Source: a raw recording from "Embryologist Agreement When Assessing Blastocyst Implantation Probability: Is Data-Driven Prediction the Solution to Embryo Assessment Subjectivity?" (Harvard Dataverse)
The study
The deposit holds 143 time-lapse recordings, each of one human IVF embryo. Its spreadsheets show that embryologists and a model graded the videos for implantation probability, and that three embryologists also gave morphology scores. There are no treatment or control groups.

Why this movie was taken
It is one of many recordings collected for grading, not chosen for a particular event, so it may be uneventful. It shows one living embryo in a round microwell of a time-lapse incubator (EmbryoScope-type, inferred). Grey is label-free transmitted light at one focal plane; there is no fluorescent marker. The large ring is the wall of the well. There are 473 frames, about 15 min apart (slightly uneven), from 0.5 h to 118.6 h on the instrument's clock; frame 100 = 25.3 h, 200 = 50.3 h, 300 = 75.3 h, 400 = 100.4 h. Clock zero is not stated (inferred: insemination). No stimulus or treatment is recorded; insemination method, culture conditions, pixel size, and this embryo's grade and outcome are not given. The frames come from a compressed video, shrunk to 360 px, corner labels blanked, one fixed contrast, no registration. Abrupt whole-field changes of position, focus or brightness are probably from the instrument or dish handling. Depth outside the focal plane is not seen.

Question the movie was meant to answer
How does this embryo's appearance change over the recording, and when do any changes occur, as a basis for grading its implantation probability?

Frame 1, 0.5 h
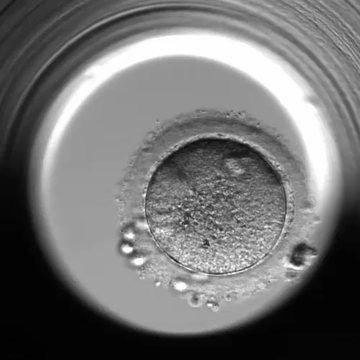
The system is a single human egg at the very start of development, probably just inseminated. It is still one undivided cell, enclosed by the zona pellucida, the thick glycoprotein coat that sperm bind and that later keeps the blastomeres together. A few rounded cells and fragments cling to the zona, probably cumulus or corona cells left after stripping.

The egg carries the mitochondria, mRNAs and proteins that run its first days. In human embryos generally, sperm entry triggers calcium oscillations, completion of meiosis II and second polar body release. Two pronuclei then form, and their breakdown leads into the first cleavage at roughly a day. Major genome activation comes around the four- to eight-cell stage, followed by compaction and a blastocyst near day five. The recording tests whether and when this embryo passes those steps, as a basis for grading.

Now the egg is round with a smooth, intact membrane, and it almost fills the zona, leaving only a narrow, grainy perivitelline space. Its cytoplasm is granular, coarser toward the centre, consistent with clustered organelles. I see no pronuclei and no certain polar body, so fertilization is not yet demonstrated, though one could lie outside this focal plane. The pale patch near the cortex is unidentified, perhaps an organelle-poor area.

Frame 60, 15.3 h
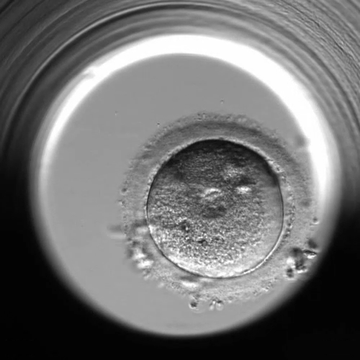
The cell is still undivided at 15.3 h, but its interior has been reorganizing in a way that points to an activated, probably fertilized egg. The coarse granules that crowded the centre dispersed toward the basal side between about 5.5 and 7.5 h. Later, granular organelles withdrew from part of the cortex. The cleared rim, faint by about 13 h and obvious now, resembles the cytoplasmic halo known in human zygotes, where microtubules growing from the sperm centrosome are thought to gather mitochondria and other organelles around the pronuclei.

A rounded body with one bright and one dark side emerged by about 12 h, had an oval outline at 13.8 h, and now sits nearer the egg's centre. It is probably a forming pronucleus, or two overlapping, being drawn inward. I cannot yet separate two outlines or count nucleoli, so normal two-pronuclear fertilization remains unproven.

The pale patch I noted earlier gained a neighbour by 3.8 h. The two could be first and second polar bodies lying above or below this plane: after sperm injection the second is extruded at 3.0 ± 1.2 h on average [PMC10794723]. Vacuoles or other organelle-poor areas would also fit.

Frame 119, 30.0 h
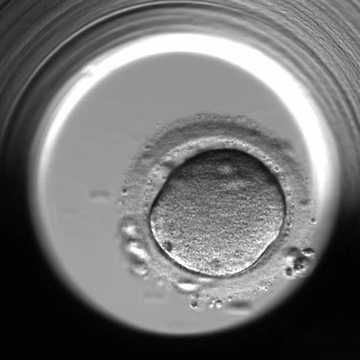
The egg has been fertilized and is now probably in its first mitosis. The central body I could not resolve at 15.3 h sharpened into two overlapping pronuclei by about 20 to 23 h, and by 25.0 h they lay pressed together, their nucleolus precursor bodies gathered along the shared border. They were larger and clearer at 27.5 h, which supports two-pronuclear fertilization, although a third outside this plane cannot be excluded.

Both envelopes were still visible at 28.3 h and gone at 28.5 h. In human zygotes, CDK1-cyclin B activity drives this breakdown, freeing the parental chromosomes for the spindle; neither is visible here. The granular organelles were spreading back into the cleared cortex as breakdown approached, which probably reflects microtubule rearrangement at mitotic entry. After breakdown the zygote pulled away from the zona, widening the perivitelline space, and its outline flattened in places, suggesting cortical actomyosin tension before cleavage. No furrow is visible yet.

If clock zero is insemination, pronuclear breakdown is somewhat late. The two pale patches have dimmed and remain unidentified.

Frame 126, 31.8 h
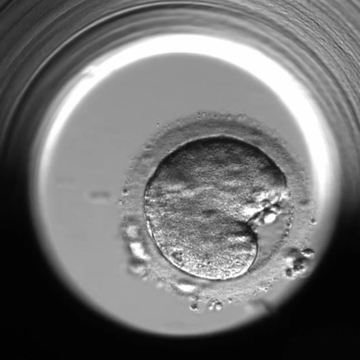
The zygote has begun its first cleavage, but the furrow has not visibly cut through. It first became rounder, keeping one slightly flattened stretch at 31.0 h, then lengthened within about half an hour until it pressed against the zona at both ends. One side was flat by 31.3 h and starting to indent by 31.5 h, and by 31.8 h the notch was deep, while the opposite margin showed only flattening and fine wrinkles at 31.5 h. Ingression is therefore strongly one-sided in this plane.

In animal cells generally, the anaphase spindle activates RhoA at the equator, assembling a contractile actomyosin ring. An off-centre spindle could make one side furrow first, but I cannot see the spindle here. The streaks across the cell are probably surface folds.

Small rounded bodies appeared at the furrow by 31.5 h and multiplied, probably membrane blebs that could retract or become fragments. Furrowing about 3 h after pronuclear breakdown fits a usual first mitosis.

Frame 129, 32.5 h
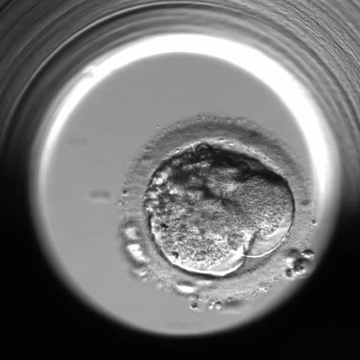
The embryo is still working through its first cleavage, and contractile activity has spread from the original furrow to much of the cell surface. By 32.3 h a broad lobe bulged beside the notch, and by 32.5 h two lobes met there at a shallower cleft. The earlier blebs are no longer distinct; they may have retracted, merged into the lobe or left this plane.

Both lobes now have a smooth, organelle-poor margin beside the cleft, possibly cytoplasm pushed into broad blebs or cortex from which organelles have withdrawn. On the opposite side, the membrane started lifting and buckling at 32.0 to 32.3 h, then by 32.5 h became crowded with small rounded bodies. Actomyosin pressure detaching membrane from cortex probably explains this; whether they retract or pinch off as fragments is undecided.

A dark, irregular crease crosses the middle, perhaps the advancing furrow, but I cannot confirm two separate blastomeres or their nuclei.

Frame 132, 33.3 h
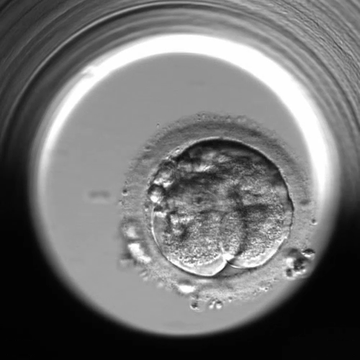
The first cleavage has now divided much of the zygote into two large blastomeres, though complete abscission cannot be seen. By 32.8 h a rounded cell lay on each side of the cleft, and by 33.0 h a sharp curved border ran inward between them, one cell apparently overlapping the other. The organelle-poor margin I described beside the cleft extended around much of both outer surfaces, so it looks more like a cortical zone than local blebs; by 33.3 h it had narrowed along one blastomere.

The small bodies on the opposite side gathered into a cluster between the cells and zona. Their persistence favours fragmentation over transient blebbing, although some could still be reabsorbed.

By 33.3 h the cells had spread against the zona, and a second crease crossed the border, with a broad smooth lobe above it. This may be continuing cortical deformation or a third cell from an abnormal division. With no nuclei resolved, I cannot call a cell number.

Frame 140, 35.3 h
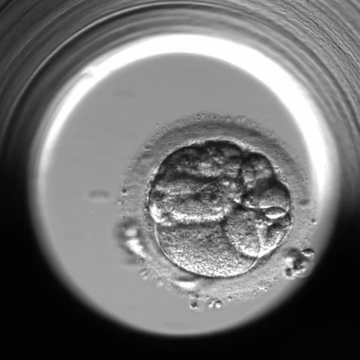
The embryo has split into at least three large compartments plus several smaller ones, so the first division now looks multi-way, favouring the abnormal division I raised at 33.3 h. By 33.5 h a notch opened opposite the original cleft, and by 34.0 h a border separated two large cells on one side. The remaining cell stood apart by 34.3 h, then creased and broke up into unequal pieces by 35.0 to 35.3 h.

This comes less than four hours after furrowing began, whereas a human two-cell stage usually lasts about 10 to 12 h, so a full cycle with DNA replication between divisions is unlikely. A multipolar spindle is a probable cause. In other embryos such direct cleavage often missegregates chromosomes, but neither spindle nor chromosomes are visible here.

Without resolved nuclei, the smaller pieces could be blastomeres or anucleate fragments. The earlier cluster beside the zona is no longer distinct, weakening my case for lasting fragments there. Organelles have refilled most of the clear cortex, suggesting the cells are leaving cytokinesis.

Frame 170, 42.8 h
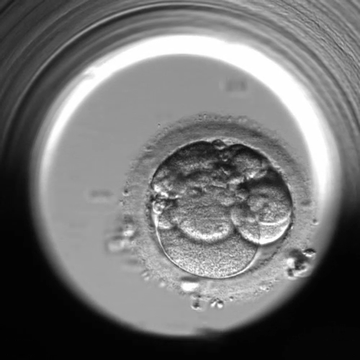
The embryo has mostly left its burst of cortical deformation and settled into a slower phase, probably interphase for the larger cells. By 36.5 h the central band had rounded into a distinct cell bulging over the large basal one. The unequal pieces beside them had given way to one broad, smooth cell, so some of what I called a break-up at 35.3 h was probably transient lobing, or pieces that merged or slipped out of focus.

The large granular blastomere against the zona has stayed whole throughout, which fits a cell copying its DNA before another mitosis. The smaller neighbours are less settled: another curved cell edge emerged by 39.0 h, and they shifted and overlapped again at 41.5 to 42.8 h. That could be rearrangement or a further division; without visible nuclei I cannot choose.

Small round bodies between the cells and zona became distinct by 39.0 h and persist, favouring true fragments here. The unequal sizes still support an abnormal first division.

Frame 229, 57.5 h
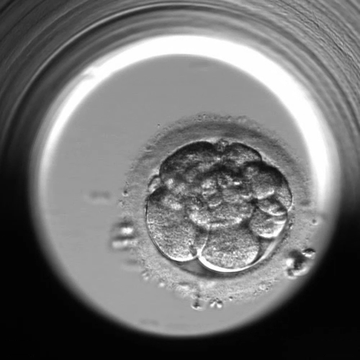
The embryo has probably passed through a second round of mitosis and then paused in another interphase. The large basal blastomere kept its outline to 44.3 h, and by 44.5 h it had given way to a narrower basal cell, with another large cell beside it and a smaller rounded one overlapping it. Division is the likeliest reading, although neighbours could have shifted too. This comes about 13 h after the first furrow, so it supports my guess of a full cell cycle with DNA replication.

The large cell on the opposite flank followed two hours later: between 46.3 and 46.8 h it was replaced by two rounded cells, so these divisions are staggered. The larger of the two then slid to the base by about 49 h, covering the narrower basal cell, which dropped out of view. From 50.0 to 57.5 h the larger cells mostly held their positions and outlines. That fits interphase, but a stalled cycle would look the same so far.

Small rounded bodies became clearer among the central cells by 55.0 h; without visible nuclei they could be fragments or small blastomeres. Cell borders remain sharp and notched, so compaction has not begun.

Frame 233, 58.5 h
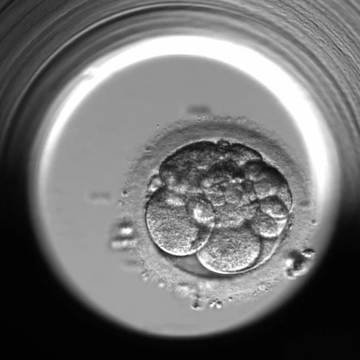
The two large blastomeres at the base of the embryo are probably entering mitosis, which would make the quiet period to 57.5 h an interphase rather than a stalled cycle. The one on the flank rounded first: its side facing the central cells bowed outward from 57.8 to 58.0 h, and by 58.3 to 58.5 h its outline was nearly a full circle, overlapping its neighbours and drawn slightly off the zona. The basal cell beside it also became rounder by 58.5 h.

In animal cells generally, CDK1 activity remodels adhesion and stiffens the actomyosin cortex while the cell swells slightly, making room for a spindle. Starting about 14 h after the division that probably produced the flank cell, and about 12 h after the one that produced the basal cell, this would fit a full cycle. Neither cell shows a furrow or resolvable chromosomes, so sliding or loosened contact remains possible.

The small central bodies shifted only slightly and the rest of the embryo held its arrangement, so any mitotic entry is not embryo-wide.

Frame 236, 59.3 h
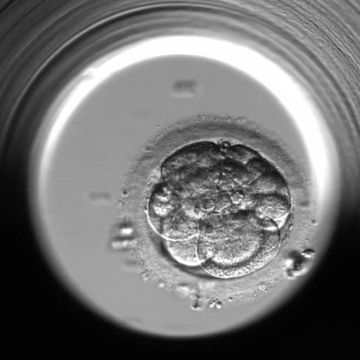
The flank blastomere appears to have divided, which supports my reading at 58.5 h that it was entering mitosis; for the basal cell the evidence is weaker. The flank cell's inner side became creased from 58.8 to 59.0 h, and by 59.3 h two rounded outlines overlapped where one had been. Each is clearly narrower than the parent, as expected when a cell halves its volume without growing.

The basal cell changed earlier: by 58.8 h its single outline had given way to an inner and an outer one, and both have persisted. Its inner outline is nearly as wide as the original cell and the outer one is about a quarter wider, so together they are too large to be its two daughters. More probably a large neighbour moved back into view beneath it, perhaps the broad, pale basal cell that was covered after 47 h, although a division tilted along the line of sight is not excluded.

The small central bodies were reshuffled, probably pushed by the moving and dividing cells. I see no nuclei re-forming, so healthy chromosome segregation remains untested.

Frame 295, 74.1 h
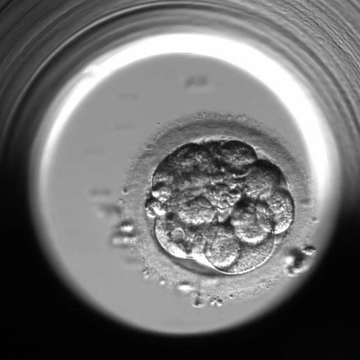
The embryo has gone through another quiet period and begun a further, staggered round of cleavage. From 59.3 to 67.3 h the basal and flank cells kept their overlapping outlines, which supports my view that the flank division near 59 h produced lasting daughters. Between 67.3 and 67.6 h the large granular cell nearer the centre lost its rounded border, a notch cut into its basal edge, and by about 69.8 h two smaller rounded cells occupied its place and persisted. This is probably mitosis. If, as its size suggested, this cell did not divide near 59 h, its cycle lasted about 21 h, which would be slow. The broader cell beneath it keeps its outline and seems undivided, so cycles differ between neighbours.

On the other basal flank, the paired outlines became one uneven contour with dark pits by 71.6 h and a clear round body by about 73 h. That body could be a vacuole, fragment or nucleus. Small bodies remain at the zona, while the central ones are harder to separate. Most borders are still notched, so compaction is not evident.

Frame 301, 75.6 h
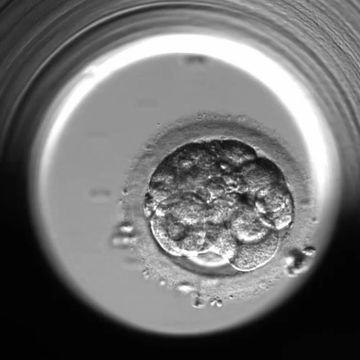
The embryo is still cleaving or rearranging on its basal side, with slow change followed by an abrupt shift. On the flank, a second rounded outline became distinct by 74.8 h beside the clear body and persisted. This may be a small blastomere or a fragment. The clear body itself darkened and widened, so a resting nucleus now seems less likely than a vacuole, fragment or small cell.

Between 75.3 and 75.6 h, the large basal cell went from a broad outline to a much narrower one, the rounded cell overlapping it lost its separate border, and the basal margin drew inward, opening a space beneath the zona. The opposite flank pressed outward against the small bodies there. The zona stayed put, so the cells moved within it.

Division of the large cell with one daughter out of view, or cells rolling past one another, could explain this; I see no furrow. Increased adhesion at the start of compaction is also possible, but notches remain between several cells, so it is not established.

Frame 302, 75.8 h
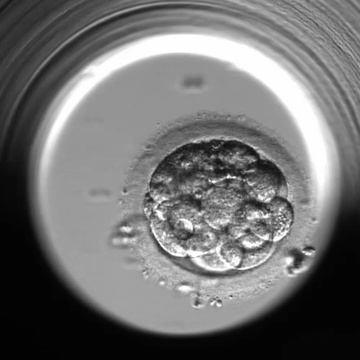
Several cells on the basal side and opposite flank have rearranged within about 15 minutes, probably with at least one further division. The rounded cell overlapping the basal blastomere has given way to two or more smaller, overlapping outlines, and a small rounded cell now bulges at the basal margin. Cleavage is the likeliest source, but no furrow is visible, so neighbours sliding into view remain possible. A large granular cell has become distinct at the centre, where small bodies were crowded; it may have rounded for mitosis or been pushed into this plane.

The zona and upper cells largely kept their places, which argues against a simple focus change or the whole embryo rolling. The flank cell beside the zona now stands out as a rounded lobe behind a deep notch, weakening my suggestion of early compaction. The crescent under the basal margin now looks granular, so part of what I called an open space at 75.6 h was probably the edge of a cell.

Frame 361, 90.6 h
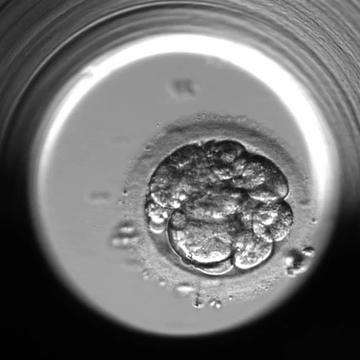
The embryo has probably begun compacting, but only in part and unevenly. In human embryos generally, E-cadherin adhesion and cortical actomyosin tension flatten blastomeres together at about this age. Here the cells opposite the basal side progressively lost their separate borders, and by 88.1 to 90.6 h they shared a fairly smooth outer contour; their darkness is only the slope of the lighting, present since the egg stage. Several flank and basal cells stayed rounded behind sharp notches, so adhesion has not drawn in the whole embryo. Such partial patterns are common: about half of human morulae in one series left cells out or extruded them [PMC9883889].

The centre kept rearranging, and by 88.1 h a broad, smooth-edged granular domain lay there. Cleaving embryos do not grow appreciably, so this is more likely cells whose borders have become indistinct, or a large undivided cell moving into focus. From about 89 h a large rounded body bulged basally, with a thin crescent beside it and space opening under the zona. A stretched cell or early fluid-filled cavity could explain this, but its granular interior makes cavitation unconvincing. Small bodies persist beside the zona, probably fragments or excluded cells.

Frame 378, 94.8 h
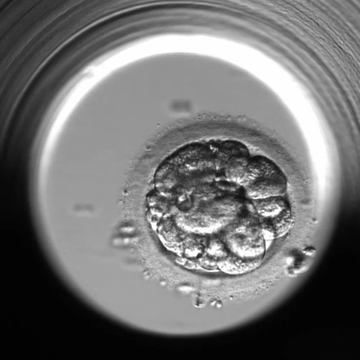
The basal side of the embryo is still cleaving or breaking up while the opposite side stays partly compacted. The large basal body kept its outline to 91.3 h, then by 92.1 h several smaller, unequal compartments occupied its place, and they have persisted. A change this fast favours division, perhaps multi-way or with fragmentation, although neighbours rolling into this plane could contribute. Without visible nuclei, the smallest pieces could be blastomeres or anucleate fragments.

The rounded flank cell also creased by 91.3 h and has appeared as two compartments since 92.1 h, probably another cleavage. The crescent beside the basal body vanished as cells filled that side, so the early cavity I considered at 90.6 h now looks unlikely.

The upper mass keeps its smooth contour, but its neighbours remain notched, so compaction has not spread around the embryo. The central granular domain has regained a clear lower edge, favouring one large cell or a tightly adhered group. A small round body beside it at 94.8 h could be a vacuole or an enclosed fragment.

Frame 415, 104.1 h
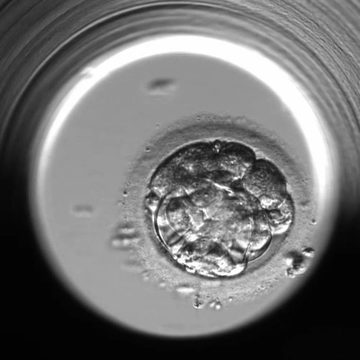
The embryo is probably starting to cavitate, turning its basal half into an early blastocyst. By 97.8 to 99.6 h the central granular domain had reached the margin behind a smooth, curved edge, replacing the lumpy outline there. From 101.1 h it became paler, and by 102.6 h thin, angular cell borders showed through it. By 104.1 h thin, curved rims flanked a clearer interior crossed by stretched folds.

In human embryos generally, outer cells seal with tight junctions and pump sodium with Na+/K+-ATPase; water follows, and the fluid stretches them into trophectoderm. Large vacuoles or flattened cells could look similar, but thin rims on both sides favour a cavity. My 94.8 h doubt about cavitation now looks too strong, and the domain was probably not simply one large cell.

The upper cells keep a smooth shared contour; whether they include inner cell mass is unclear. Flank cells stay rounded behind notches, perhaps excluded from the epithelium, and small bodies remain beside the zona. The zona has not visibly thinned, so expansion has not begun.

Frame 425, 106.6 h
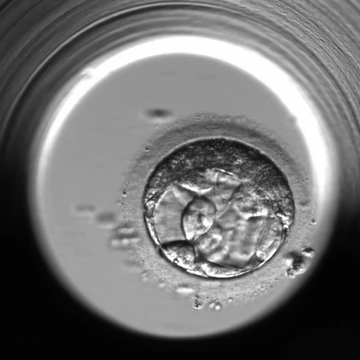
The embryo has become a blastocyst, its cavity enlarging within about two and a half hours until the embryo fills the zona. From 104.6 to 105.3 h the basal half cleared on one side behind a thin, stretched rim. The gap under the zona closed by 105.8 h, and the notches around the flank cells became shallower, then disappeared by 106.6 h. That strengthens my cavitation reading; fluid entering faster than it leaks would imply a reasonably sealed epithelium.

The flank cells I thought might be excluded now form part of the smooth contour, so that looks less likely, although pressure could simply be flattening them against the zona.

A rounded cell became distinct within the cavity by 104.6 h. It remains tethered to the upper mass and basal wall, and was being stretched by 106.6 h, probably by adhesions that resist expansion. The upper cells now form a broad granular cap, but no compact inner cell mass is distinguishable. The embryo is only about 2% wider than the original egg and the zona is at most slightly thinner, so real expansion is only beginning.

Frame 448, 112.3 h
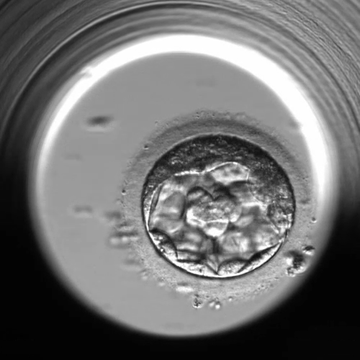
The blastocyst expands, contracts and refills, stretching the zona for the first time. Its cavity cleared and its diameter grew about 3% to 108.8 h, about 5% beyond the original egg, and the zona on its upper side thinned by roughly an eighth. By 109.6 h the outline had shrunk back to its 106.6 h width and become notched while cells crowded the interior. After a slight recovery it dipped again near 111.1 h, but by 112.3 h it pressed smoothly against the zona, about 2% wider than at 106.6 h.

The loss of diameter corresponds to only about a tenth of the volume, so these are contractions, well short of the collapse that some clinics define as losing more than half [PMC6993169]. Fluid may leak where dividing cells round up and briefly break their seal [PMC11247853], before resealing and pumping. Recovery favours a working epithelium.

The stretched cavity cell lost its basal attachment and rounded up by 107.6 h, consistent with adhesions giving way. A larger lobed cluster occupied the centre by 111.3 h. It could be that cell's daughters, neighbours pushed inward, or inner cell mass seen end-on; I cannot assign its identity.

The basal wall now shows a few broad cells bulging inward between pointed junctions, suggesting a sparse trophectoderm.

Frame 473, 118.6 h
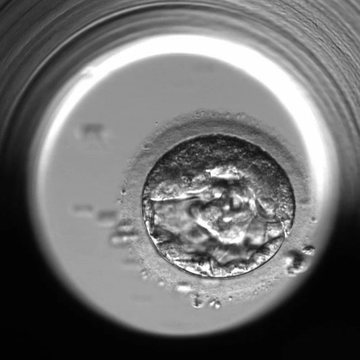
The blastocyst reaches its greatest expansion, then contracts, refills and contracts again, giving back about half of the gain by the end. At 113.6 h it was about 10% wider than the egg, with the upper zona thinned by about a fifth. Within the next frame trophectoderm on the flank nearest the clinging debris began to round into the cavity, and by 115.1 h the diameter had dropped about 5%. It regained about half by 115.8 h, then fell again from 116.1 h as cells on the opposite flank rounded. By 117.6 h the cavity was crowded with lobed cells and the outer contour slightly notched; by 118.6 h the contour was smooth and part of the cavity had cleared again.

The rounding resembles mitosis, which can loosen epithelial junctions and let fluid escape, and its timing with each loss fits. I see no furrows, so contraction or cell extrusion remain possible. Repeated refilling supports working ion pumps and resealing, though the cavity is still smaller than at 113.6 h.

The central cluster showed a distinct rounded cell from 114.3 to 116.6 h, then became a broader granular mass. It may be inner cell mass, but I still cannot separate it from inward-pushed trophectoderm. The zona, about a tenth thinner than at the start, is unbroken, with no hatching.

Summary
A human embryo develops by dividing egg cytoplasm into adhesive blastomeres, then sealing an outer epithelium that pumps fluid into a cavity. This egg was undivided at 0.5 h, cleared organelles from part of its cortex by 15.3 h, and showed two apposed pronuclei at 25.0 h. Both envelopes disappeared between 28.3 and 28.5 h. A one-sided furrow indented the zygote by 31.5 h, and intense cortical deformation followed. By 35.3 h the cell had become at least three large compartments, probably through a multi-way division, although some lobes proved transient.

Further, staggered divisions probably occurred at 44.5 and 46.5 h, near 59 h, at 67.5 h, near 75.5 h and at 91 to 92 h. Compaction was partial by 88 to 90.6 h, with several cells still rounded behind notches. A cavity probably began forming at 101 to 104 h, and the blastocyst filled the zona by 106.6 h. It then expanded in pulses, each followed by contraction, peaking at 113.6 h about 10% wider than the egg with the zona about a fifth thinner. It ended at 118.6 h partly shrunken, in an unbroken zona, with no hatching.

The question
The movie answers the descriptive question partly, and well for the main transitions. The pronuclear stage (about 20 to 28.3 h), first furrow (31.5 h), irregular first division (33.3 to 35.3 h), uneven compaction (90.6 h) and blastocyst formation (104.1 to 106.6 h) are visible at roughly these times. Exact cell counts, nuclear content, fragment identity and inner cell mass quality are not resolved in one plane, so the later cleavage times are less certain. For grading, the late pronuclear breakdown, irregular early cleavage, unequal cells, fragments and partial compaction count against the embryo, while cavity formation and refilling count for it. The movie cannot reveal implantation, and I cannot assign a probability from it.

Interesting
First, the embryo cavitated despite a probable multi-way first division. In a small human series, division of the zygote into three or more cells went with arrest, and cells left outside blastocysts had lost many chromosomes [PMC5575028]. Here viable lineages may have survived while abnormal cells arrested or were diluted. I am moderately sure of the division and unsure of its chromosomal effect. Live DNA and tubulin imaging in research-donated embryos, followed by single-cell sequencing, would test it.

Second, flank cells that stayed rounded through 104.1 h joined the smooth contour by 106.6 h. They may have entered the trophectoderm late, or merely been flattened by cavity pressure. I am confident of the shape change, not the fate. Lineage tracing with ZO-1, E-cadherin and GATA3 staining would distinguish these.

Third, the blastocyst contracted by about 3 to 5% in diameter around 109.6, 115 and 117 to 118 h, and recovered at least partly each time. The last two losses came as trophectoderm cells rounded inward. Mitosis or contraction may open junctions in a sparse trophectoderm. The pulses are clear, the cause is speculative. Imaging chromosomes, myosin and a leaked fluorescent dextran, with myosin inhibition, would test it.

